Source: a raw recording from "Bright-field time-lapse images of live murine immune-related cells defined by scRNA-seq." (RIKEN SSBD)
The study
The depositors filmed single live mouse cells without labels, then isolated each with an automated cell picker and assigned its type by single-cell RNA sequencing. One set covers three cell lines (T cell, leukemia, hematopoietic progenitor), apparently imaged as a mixture (inferred from the file name); the other covers primary CD4+ T, CD8+ T and B cells.

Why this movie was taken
It is one of many recordings pairing a cell's appearance with its sequenced type; it was not chosen for a particular event. This cell was assigned to the T cell line. No treatment, stimulus or control is recorded; medium, temperature and substrate are unknown. Greyscale bright field, one focal plane, 20x objective; brightness is optical contrast and depends on focus, not a reporter. 30 frames, 1 min apart, 0 to 29 min. The field is 32 x 32 µm (0.08 µm per pixel as shown, enlarged 4x from 0.32 µm pixels, so fine detail is limited). The crop appears re-centred on the profiled cell in each frame (inferred), so travel across the dish cannot be read. The profiled cell is presumably the one nearest the centre; any other cell is of unknown type.

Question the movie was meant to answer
What do the shape, outline and internal texture of this cell look like over 29 min, do they change, and how does it sit relative to any neighbour in view?

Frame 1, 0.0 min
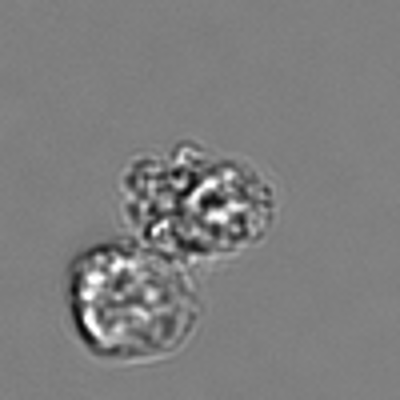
The system is a cultured mouse T-line cell with one neighbour of unknown type, possibly from any of the three lines. A lymphoid cell like this is mostly nucleus, wrapped in a thin cytoplasm holding mitochondria and vesicles, and bounded by a membrane tethered to a contractile actin-myosin cortex. That cortex sets the outline: even tension keeps a suspended cell round, polarised actin growth and contraction elongate it, and local detachment of membrane from cortex lets pressure push out blebs. With no stimulus recorded, the recording probes only spontaneous shape and contact behaviour over 29 min.

The cell nearest the centre, presumably the profiled one, is already irregular. It is about 12 by 9 µm, with a rounder body on one side and a cluster of knobbly lobes on the other, including a small bulge from its upper edge. The lobes could be dynamic blebs, a ruffled rear or front of a polarised cell, or apoptotic fragmentation; one frame cannot separate these. Its coarse, high-contrast interior suggests dense organelles or vacuoles, though focus contributes.

The neighbour, about 10 µm across, is rounder, but a thin, slightly angular margin spreads from its flank below the profiled cell. An intact membrane over a mostly even cortex, with one low-lying protrusion, would fit. The two cells touch or nearly touch at the lobed side, but adhesion is not yet shown.

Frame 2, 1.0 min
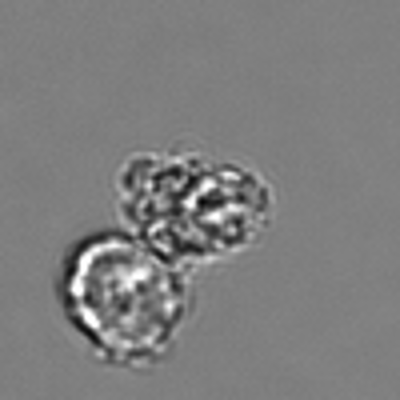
The neighbour reshapes most in this minute. It draws in the thin, slightly angular margin on its flank below the profiled cell, leaving a rounder, more compact body with small knobs along the edge farthest from the contact. That speed fits cortical actomyosin pulling back a low-lying protrusion, with the knobs as small blebs or retraction remnants. Its sharper rim and altered interior could partly reflect a focal shift or the cell rolling.

The profiled cell keeps its overall shape and its coarse interior pattern, but the small upper bulge has nearly gone, leaving only a faint outline. In other cells, blebs are typically retracted over 1–2 min as a cortex re-forms beneath the membrane and contracts (PMC4632591), so retraction is plausible, though defocus is not excluded. The larger lobes persist, so they are not all fast-cycling blebs. The lower lobe still abuts the neighbour, even as the neighbour reshapes; this permits adhesion without proving it.

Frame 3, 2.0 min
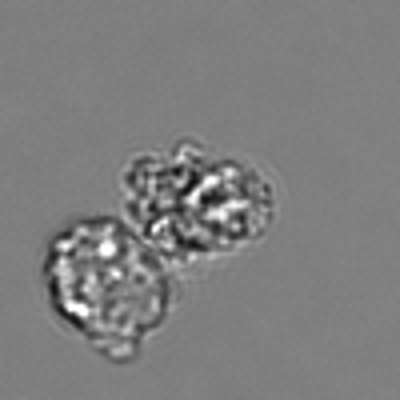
The neighbour keeps remodelling its surface. The small knobs on its edge farthest from the contact give way to one broader protrusion, about 3 µm wide and joined to the body by a slight neck. A bleb would fit, with cytoplasm pushed out where the cortex is weak or detached, and so would a retracting tail; one frame per minute cannot show which. The neighbour's body also shifts about 1.5 µm up along the profiled cell's lobed side, away from the protrusion, which makes a trailing tail somewhat likelier than a leading front. Its inner granules change pattern, probably because it rolls or its cytoplasm is stirred, with focus contributing. The two cells still abut along the lobed side, so the contact tolerates this movement, though simple crowding would look the same.

The profiled cell keeps its coarse interior and large lobes. Its upper bulge is distinct again at the same site, so the full retraction suggested at 1 min is less secure: the bulge may have refilled at a persistent weak spot in the cortex, or merely left and re-entered focus.

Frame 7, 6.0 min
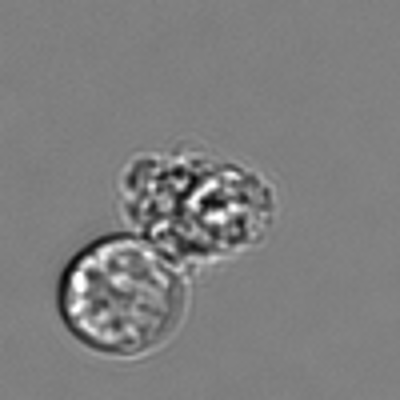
The neighbour rounds up and then comes to rest. Its necked protrusion is gone by 3 min, its outline is nearly circular by 4 min, and it stays so to 6 min, about 10 µm across. This fits a cortex that has pulled the protrusion back in and evened out its tension. Reabsorption within a minute makes a bleb or short-lived protrusion likelier than a lasting tail. It moves about 1 µm per minute until 4 min, then only 0.1–0.3 µm per minute while round, so movement stops with the shape changes, as expected if its own cortex drives both. Its granules still rearrange every minute, so the cytoplasm is probably stirred, though the cell could turn on the spot. A thin granule-poor crescent lies under the lower flank, reaching the contact at one end, and is clearest at 6 min. That could be organelle-free cytoplasm or a shallow bleb, though the rim is optically weak on that side.

The profiled cell barely changes: its lobes and its interior pattern hold their positions minute after minute. Living T cells keep organelles moving with ATP-driven work, and ATP depletion reduces that motion (PMC7514293). Quiescence or anchorage would not by itself still an interior, so this cell is probably energy-depleted, dying or dead. Its upper bulge fades and reappears at one site, so it is no clear sign of bleb cycling.

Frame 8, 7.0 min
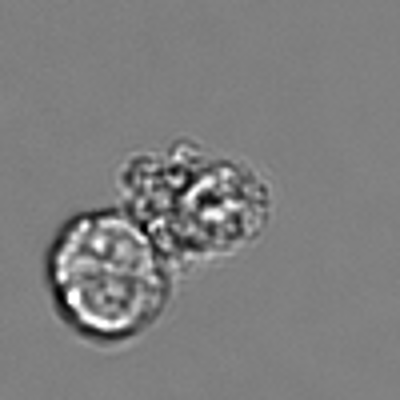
The neighbour starts moving again: it travels about 1.5 µm up along the profiled cell's lobed side in one minute, after almost no movement over the previous two. It stays pressed against the lobes, now more beside them than beneath. Sliding or rolling over a weak contact fits, whether it crawls or is carried by fluid or settling; the sudden start from rest makes steady drift less likely. A firmly anchored patch looks less likely, though a contact that breaks and re-forms would also fit.

Its thin crescent narrows and gains texture, leaving a curved boundary between it and the main body. Cytoplasm and organelles may be entering a shallow bleb as its cortex rebuilds, or the cell may have turned. Because the body moves away from the crescent, it is unlikely to be a leading bleb.

The profiled cell keeps its lobes and coarse interior, and its upper bulge is distinct again at the same site. The neighbour's movement barely deforms it.

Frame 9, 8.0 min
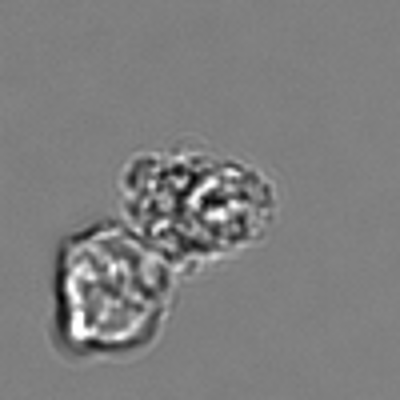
The neighbour loses its even rounding within this minute. Its flank farthest from the profiled cell flattens into a nearly straight face between two blunt corners, and the opposite lower margin also becomes oblique. A round cell turns angular when cortical tension or protrusion differs from place to place, so actomyosin has probably tightened along the flat faces, or actin has pushed at the corners. The rounding seen from about 4 min was therefore a pause in remodelling, not a settled state. The crescent is no longer distinct and granules are redistributed, which fits reabsorption of a shallow bleb, but the cell could have turned instead.

The neighbour's body drops back about 1 µm, undoing much of the previous minute's slide, yet still abuts the lower lobe, so contact survives without visibly stretching either cell.

The profiled cell keeps its lobes and coarse interior. Its upper bulge again fades to a faint outline, as at 1 min, and a small knob is clearer on its lower edge near the contact; focus could account for both.

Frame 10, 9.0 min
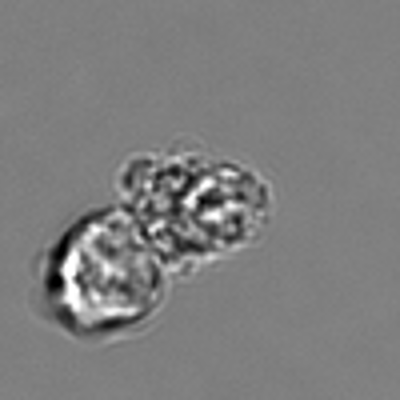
The neighbour reverses the angular shape of 8 min within one minute. Its flat outer face bows into a smooth arc and its upper blunt corner disappears, so the faceting was short-lived. Cortical tension has probably evened out along that flank as actomyosin relaxed or was redistributed, though a roll could bring a different profile into view. A thin, low-contrast fringe now extends beyond its rim on the side away from the profiled cell. It may be a shallow bleb or a thin protrusion, but this far-side rim also has stronger contrast, so tilt or defocus could contribute.

The neighbour also moves about 1.3 µm back up toward the lobes, reversing its drop in the previous minute, and now meets the middle of the lobed side. Such back-and-forth steps fit a weakly held cell shifting as it deforms better than steady crawling. The lobed margin there is less distinct, so the cells may be pressed together or partly overlapping; wider contact does not by itself show stronger adhesion.

The profiled cell otherwise keeps its lobes and interior. Its upper bulge stays faint, while its lower knob persists, making a real surface structure more likely there than passing focus.

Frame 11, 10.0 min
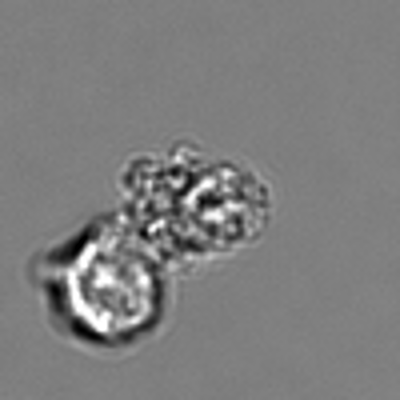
The neighbour polarises again, just one minute after rounding. The shallow fringe on its side away from the profiled cell gives way to a blunt, wedge-like projection about 2 µm long, and the flank between this and the contact straightens. A local actin-driven protrusion with tensed cortex beside it would fit, as would a retraction fibre or a bleb. Appearing where the fringe lay makes that fringe more likely a real surface structure than defocus alone, although strong rim contrast suggests tilt too.

The neighbour's granular core shifts about 1 µm away from the lobes and looks more compact, while a paler, narrower zone still reaches the contact. Cytoplasm may be held there by weak adhesion as the body moves off, but overlap or rolling could look similar.

The profiled cell keeps its lobes and coarse interior. Its upper bulge is distinct again at the same site, while its lower knob blurs, weakening the previous note's case against passing focus.

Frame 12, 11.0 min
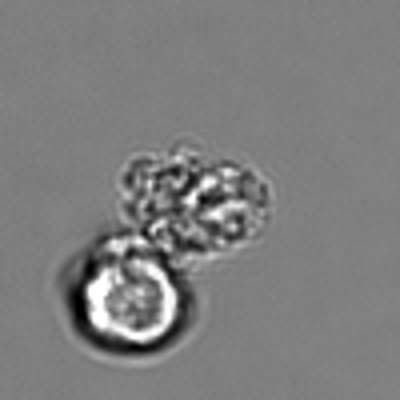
The neighbour withdraws its wedge-like projection and rounds up within this minute, while its body shifts about 2 µm away from where the projection had been and back beneath the lobes. Moving away from the projection makes a retracting tail likelier than a leading protrusion, though a reabsorbed bleb that happened to lie behind would fit too. The strong rim contrast now encircles most of the body, as expected if contraction has made the cell taller and more spherical, although a change in focal height would do the same.

Toward the profiled cell, the neighbour keeps a shallow cap about 4 µm wide, set off from its body by a dark boundary. This may be a bleb, or cytoplasm held back at a weak contact. The slide along the lobes has reversed, and the contact narrows to the lower lobe.

The profiled cell's middle lobed margin is distinct again, so overlap by the neighbour probably obscured it at 9 and 10 min. Its lobes persist and its upper bulge fades again, with no clear shape response to the neighbour's movement.

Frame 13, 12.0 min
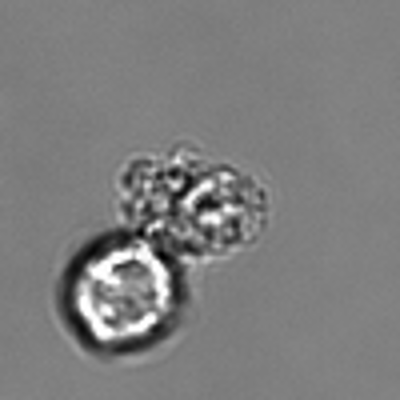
The neighbour reabsorbs or refills its contact-side cap within this minute. The dark boundary that set the cap off is gone, and one strong rim now runs around a body about 10 µm across. The cap's outer edge barely recedes while the body moves about 1 µm and fills the shoulders beside it. This suggests that cytoplasm moved into the cap as a new cortex formed, rather than the cap being pulled back. A quickly repaired bleb would fit, although a roll could hide the boundary. The inner rim is slightly angular, with a blunt corner at the contact, so cortical tension may still be uneven, or weak adhesion may hold that spot.

The contact remains confined to the lower lobe, showing that the cap was not needed to keep the cells together.

The profiled cell keeps its lobes and outline. The bright streaks in its rounder part change shape, which could reflect organelle movement or a slight tilt or focus change.

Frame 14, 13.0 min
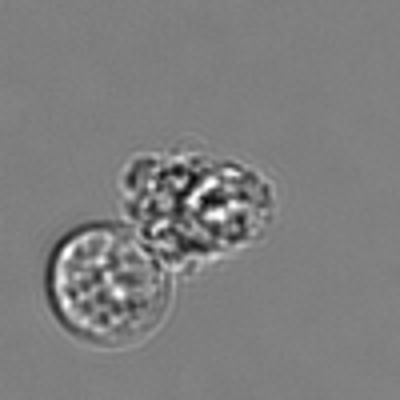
The neighbour most likely settles or rolls back toward the focal plane in this minute. Its heavy rim fades except on the side away from the profiled cell, yet its width stays near 10 µm, so flattening or spreading is not needed to explain the change. The profiled cell stays comparably sharp, which favours vertical movement or tilt of the neighbour over a large focus shift. The strong rim at 11 and 12 min is therefore weak evidence for contraction, and the angular inner rim may also have been optical.

The neighbour's outline is now smooth and round, consistent with an even cortex and intact membrane. Many granules are resolved, with a granule-poor crescent along its lower flank from the contact. It lies on the same flank as at 6 min although the granules have rearranged since, which favours a fixed tilt or uneven illumination, or a zone kept in place by the contact, over a patch carried round by a rolling cell.

The neighbour shifts about 1.5 µm up the lobed side but still abuts the lower lobe. The profiled cell's lobe and small lower knob are clearer, probably because they are less obscured; its main lobes and interior persist, while its upper bulge is only a faint outline.

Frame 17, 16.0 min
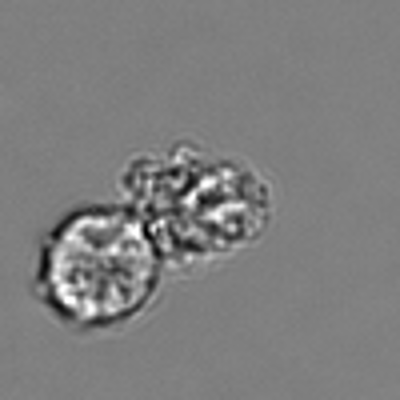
The neighbour holds a smooth, even outline until 15 min, then roughens within the next minute. Two small knobs and notches appear on its side away from the profiled cell, fitting small blebs or short protrusions where the cortex has become uneven. Its granules rearrange every minute even while it stays round, so either the whole cell turns or its cytoplasm is being stirred; an even outline does not mean an inactive interior. By 16 min it looks slightly narrower and a heavy rim encircles it, but finer texture in both cells suggests a focus change, so contraction is not secure.

After 14 min, the neighbour moves about 1.5 µm up along the lobes, having shifted less than 0.5 µm in the minute before, and a dark boundary marks a broader contact by 16 min. Renewed sliding or rolling fits; stronger adhesion is not shown.

The profiled cell keeps its main lobes and bright interior streaks. Its upper bulge, faint through 15 min, is distinct again at the same site, favouring a persistent structure moving through focus over repeated blebbing.

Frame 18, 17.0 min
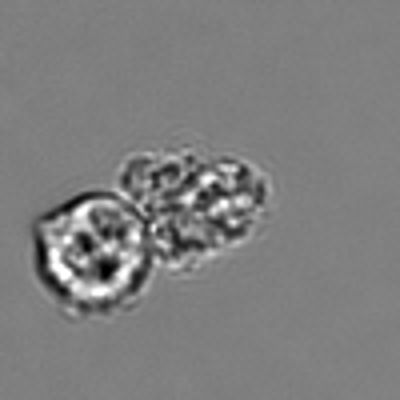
The neighbour polarises again: one of the small knobs seen at 16 min has probably grown or been drawn out into a blunt corner on its side away from the profiled cell, and the flank between that corner and the contact straightens. Local actin protrusion with tensed cortex alongside would fit, as would membrane held at an attachment point. This resembles the wedge at 10 min, but the body now shifts about 1 µm partly toward the corner, so a trailing tail is less likely here. Small scallops also roughen its lower margin, consistent with minor blebbing. Its interior changes to a few coarse, high-contrast patches, which may reflect turning or vacuole movement, though focus contributes.

That shift carries the neighbour up the lobed side, so its shoulder now also abuts the upper lobe. The lobes do not visibly deform, so weak sliding contact still suffices.

The profiled cell keeps its lobes and outline. Its interior streaks break into smaller patches while its upper bulge fades again, so a slight tilt or focal shift could explain both.

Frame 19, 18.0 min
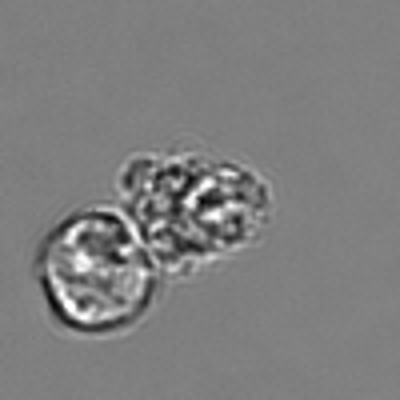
The neighbour loses its polarised shape within this minute: the blunt corner is almost gone, leaving at most a faint shoulder on that flank, and the scalloped lower margin is smooth. Its cortex has probably drawn the corner in and evened out its tension, with any small blebs reabsorbed. The body shifts about 1.5 µm back down the lobes, partly away from where the corner was, so the corner did not lead sustained crawling. Its width hardly changes, and its coarse dark patches give way to different texture, so rolling could also have hidden the corner.

The shift opens a small gap at the upper lobe, while contact continues along the middle and lower lobes. Contact there thus parts within a minute without visibly stretching either cell, as weak or no adhesion would allow.

The profiled cell's paired interior streaks and middle lobe are distinct again, which supports tilt or focus, rather than lasting organelle rearrangement, as the cause of the fragmentation at 17 min. Its upper bulge stays faint.

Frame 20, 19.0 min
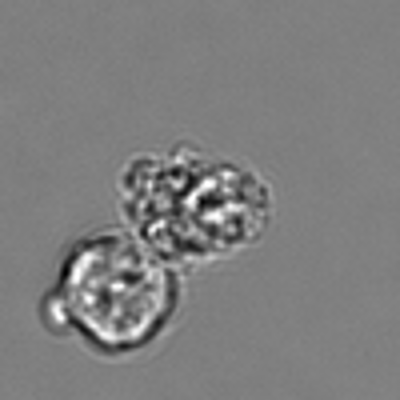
The neighbour polarises sharply in this minute: its body moves about 2 µm beneath the lobes, and a compact knob about 2 µm wide appears on its trailing side, joined by a neck. The knob sits almost where the cell's edge lay at 18 min. Membrane and cytoplasm were therefore probably left behind at a substrate attachment or as a contracting, uropod-like tail while the body moved on. A bleb that happened to form there would also fit, since the intervening steps were missed. The flank below the knob straightens toward a blunt lower corner, consistent with uneven cortical tension, and the granules rearrange again, so the cell may also have turned.

The slide withdraws the neighbour from the middle lobe, leaving contact at the lower lobe. The boundary there is blurred, so partial overlap is as likely as closer adhesion.

The profiled cell keeps its lobes and paired interior streaks. Its upper bulge is distinct again at the same site, while its lower knob fades near the shifted contact, possibly through overlap or focus.

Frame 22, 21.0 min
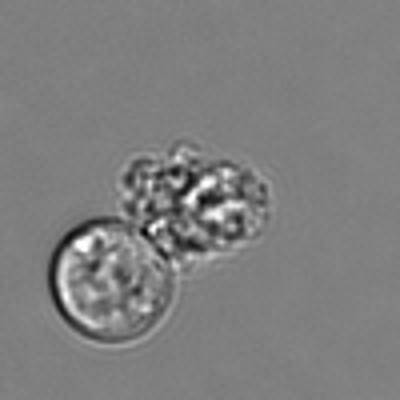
The neighbour goes through another cycle of reshaping and rounding. By 20 min its necked knob is gone and the body's margin, now a blunt corner, lies almost where the knob's tip had been. Cytoplasm probably refilled the knob as its cortex rebuilt, or the body recoiled toward an attached spot. Either is less like the travelling tail suggested at 19 min.

At that moment the cell is polygonal, with a dented upper flank and a ragged, granular side facing the lobes, consistent with uneven cortical tension and small protrusions at the contact. By 21 min it is smooth and circular, about 10 µm across, so tension has probably evened out again. Repeated recovery argues for a live, regulated cortex rather than progressive collapse.

As it rounds, the neighbour moves about 1.5 µm back up the lobes, and a sharp, nearly straight boundary about 3 µm long marks the lower-lobe contact. The cells may be pressed together, but adhesion remains unproven. The profiled cell hardly changes, and its upper bulge stays distinct throughout.

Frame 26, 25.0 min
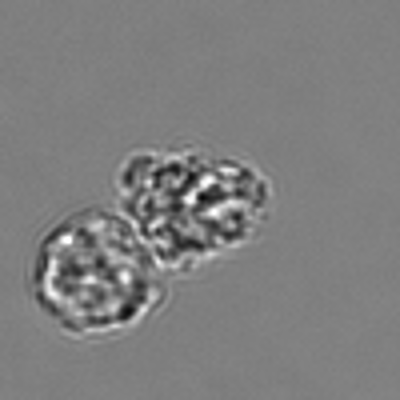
The neighbour's round phase ends again. It stays smooth until 22 min, shows a slight blunt corner at 23 min, then turns flat-sided and about 1 µm narrower at 24 min. By 25 min its margin is scalloped, with a pale bulge beside the contact. Uneven cortical tension followed by small blebs or protrusions would fit, although a change of focus sharpens the roughness. The bulge's outer edge lies almost where the flank was at 24 min, while the body has moved about 2 µm away. Cytoplasm was therefore probably left behind, or a bleb filled that space.

The sharp boundary at the lower lobe gives way to a pale seam by 25 min, so the contact seems to loosen without stretching either cell, as weak adhesion would allow.

The profiled cell keeps its lobes and paired interior streaks. Its upper bulge fades as its lower knob clears, the same inverse pattern seen at 10, 13 and 19 min. That favours rocking or focus over blebbing, and weakens overlap as the cause at 19 min.

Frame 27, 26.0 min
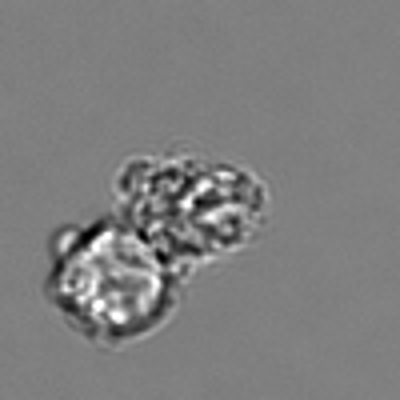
The neighbour polarises again in this minute: its body shifts about 1.5 µm along the lower lobe, and a compact knob almost 2 µm wide remains on its trailing flank, inside the area the body covered at 25 min. As at 19 min, cytoplasm was probably left behind at an attached spot or in a short contractile tail, though a new bleb could have formed there. The flank beside the knob straightens, which fits uneven cortical tension.

On the opposite side, the body advances into the pale bulge seen at 25 min while the outer edge moves little. Cytoplasm therefore probably refilled the bulge, much as the cap filled at 12 min. A heavier rim and coarser granules suggest a turn or change in height as well.

The pale seam at the lower lobe gives way to two dark patches, so the loosening at 25 min was brief; closer pressing or overlap fits, and adhesion remains unproven. The profiled cell keeps its lobes, paired interior streaks and lower knob, with its upper bulge still faint.

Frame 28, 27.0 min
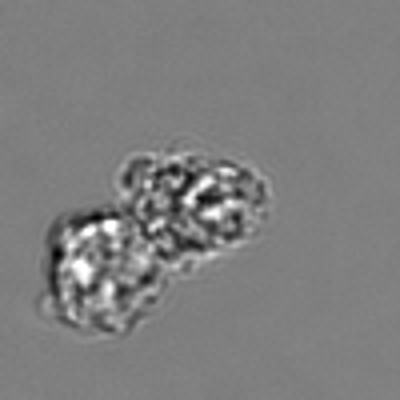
The neighbour absorbs its trailing knob within this minute, but it becomes angular instead of rounding up. Its body shifts about 1 µm toward the knob's former site, where a blunt corner now reaches roughly as far out as the knob did. As at 20 min, cytoplasm probably refilled the knob or the body recoiled toward an attached spot, which argues against a lasting tail. The opposite flank, smoothly arched at 26 min, draws in by more than 1 µm to an oblique, slightly scalloped face, consistent with local cortical contraction. A smaller, fainter knob now lies farther down the outer flank; it could be a new bleb or the old knob carried round by rolling. The thoroughly rearranged granules make a turn plausible.

The two dark patches at the contact vanish and the boundary blurs, so they marked no stable junction; the cells still meet or overlap along the lower lobe. The profiled cell keeps its lobes, paired streaks and lower knob, with its upper bulge faint.

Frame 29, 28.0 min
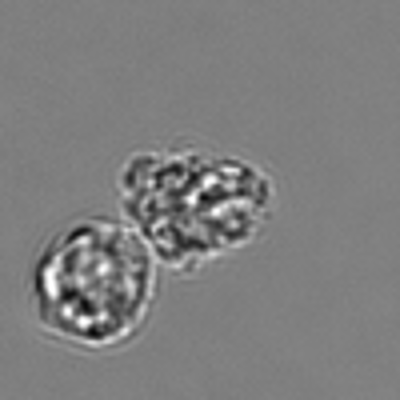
The neighbour rounds up again within this minute. Its upper blunt corner draws in, the oblique scalloped face bows out into a smooth arc, and one continuous rim encloses a body about 10 µm across. Cortical tension has probably evened out as local contraction relaxed, though turning could contribute, since the granules are rearranged again. A small corner remains on the lower outer flank, almost where the faint knob lay at 27 min, so cytoplasm probably refilled that knob as the body shifted about 1 µm toward it.

This shift carries the neighbour away from the lobes, and a thin, sharp seam now replaces the blurred boundary along the lower lobe, whose margin is clear. Partial overlap therefore probably caused the blur at 27 min. The neighbour still abuts the lobe without visible stretching, so adhesion remains unproven.

The profiled cell keeps its lobes and lower knob, with its upper bulge faint. Its interior streaks partly break up, as at 17 min, more likely through tilt or focus than organelle movement.

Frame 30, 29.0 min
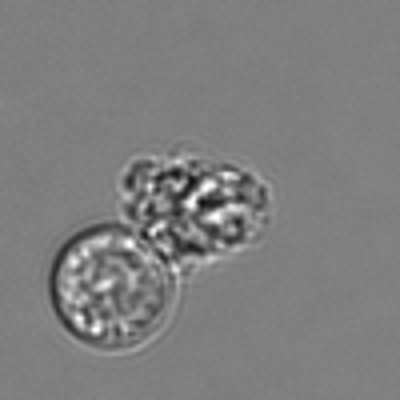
The neighbour completes its rounding in this minute: it draws in the last corner on its outer flank, and its body, still about 10 µm across, becomes smooth and circular. Its cortical tension has probably evened out. The body moves about 1.5 µm away from that corner and leaves nothing behind, so any attachment there was released. Its coarse patches give way to many fine granules, with a granule-poor crescent on the side beside and below the contact, the same flank as at 6 and 13 min. Because it returns to one flank each time the cell is round, while the granules rearrange freely, a fixed tilt or optical effect is at least as likely as organelle-poor cytoplasm.

The shift presses the neighbour under or over the lower lobe. Fine stripes replace the thin seam and obscure the lobe's margin and knob, favouring overlap over a new junction.

The profiled cell's paired streaks return, supporting tilt or focus at 28 min. Over 29 min its lobes and coarse interior keep almost the same pattern, with no visible organelle movement, new blebbing or further fragmentation. A resting but living T cell should still stir its interior with ATP-driven work (PMC7514293), so the profiled cell is probably dying or dead, perhaps stopped after an earlier apoptotic blebbing phase, though no viability marker confirms it. The neighbour repeatedly deforms and recovers, and lasting adhesion remains unproven.

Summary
The T-line cell and its neighbour share one environment but behave very differently. The profiled cell keeps an irregular body with knobbly lobes from 0 to 29 min, and its coarse interior is essentially frozen: from one minute to the next its pattern matches itself almost perfectly (median correlation 0.97), whereas three other cells of the T line, filmed in the same way, reach only 0.34–0.70. Its upper bulge is distinct at 0 and 21 min and faint at 8, 13 and 29 min, always at one site. It fades together with small changes across the whole interior (for example at 17 and 28 min), so tilt or focus explains it better than repeated blebbing.

The neighbour, of unknown type, alternates between roundness and deformation. It is round at about 4–6, 13–15, 21–22 and 29 min. It is angular, knobbed or scalloped at 8, 10, 17, 19–20 and 24–28 min. Its granules rearrange completely every minute. While round it is nearly still, about 0.4 µm per minute; otherwise it moves about 1.3 and up to about 2 µm per minute, back and forth along the lobes, yet stays in apparent contact. A cortex whose actomyosin tension becomes uneven and then evens out would produce these shapes and steps, with knobs and bulges mostly refilled or reabsorbed within a minute or two. Rolling and focus contribute.

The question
The movie answers this largely for appearance. The profiled cell is about 12 by 9 µm, a rounder body with lobes on one side, and a coarse interior with paired bright streaks. Frames at 0, 8, 13, 21 and 29 min show that its outline and texture persist, with only minor changes that tilt or focus could cause. The neighbour abuts or overlaps its lobed side throughout, mainly at the lower lobe, while changing shape itself (8 versus 13 min). Adhesion and overlap in depth remain unresolved in one focal plane; viability is not measured, but the frozen interior makes death likely. That the still cell is the sequenced one is inferred from its central position.

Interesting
1. The profiled cell's interior does not rearrange, while the neighbour's and those of other T-line cells do. In Jurkat T cells, ATP depletion slows organelle motion (PMC7514293) and gives their contents a more uneven, clumped distribution (PMC8508806), which would fit this still, coarse interior. The cell is therefore probably energy-depleted, dying or dead; quiescence or anchorage alone would not still its organelles. Confidence is high for the contrast, moderate for the cause. Annexin V, a membrane-impermeant DNA dye and a mitochondrial potential dye could test this, alongside the mitochondrial read fraction from sequencing.

2. The neighbour moves when it deforms and rests when it is round. This couples its steps to its own cortex rather than to drift or fluid flow, though one cell over 29 min gives few round phases and rolling may mimic some changes. Confidence is moderate. Faster imaging in several planes with an F-actin reporter, with and without ROCK or myosin II inhibition, would test it.

3. The cells stay together although the contact slides, narrows and changes appearance. This could mean weak adhesion, a thin tether or chance proximity. Confidence is low. Gentle flow, integrin blocking and membrane dyes would test it. If the two were picked together, much of the RNA, and so the T-line label, could come from the active neighbour; doublet and read-quality analysis could check, if their types differ.

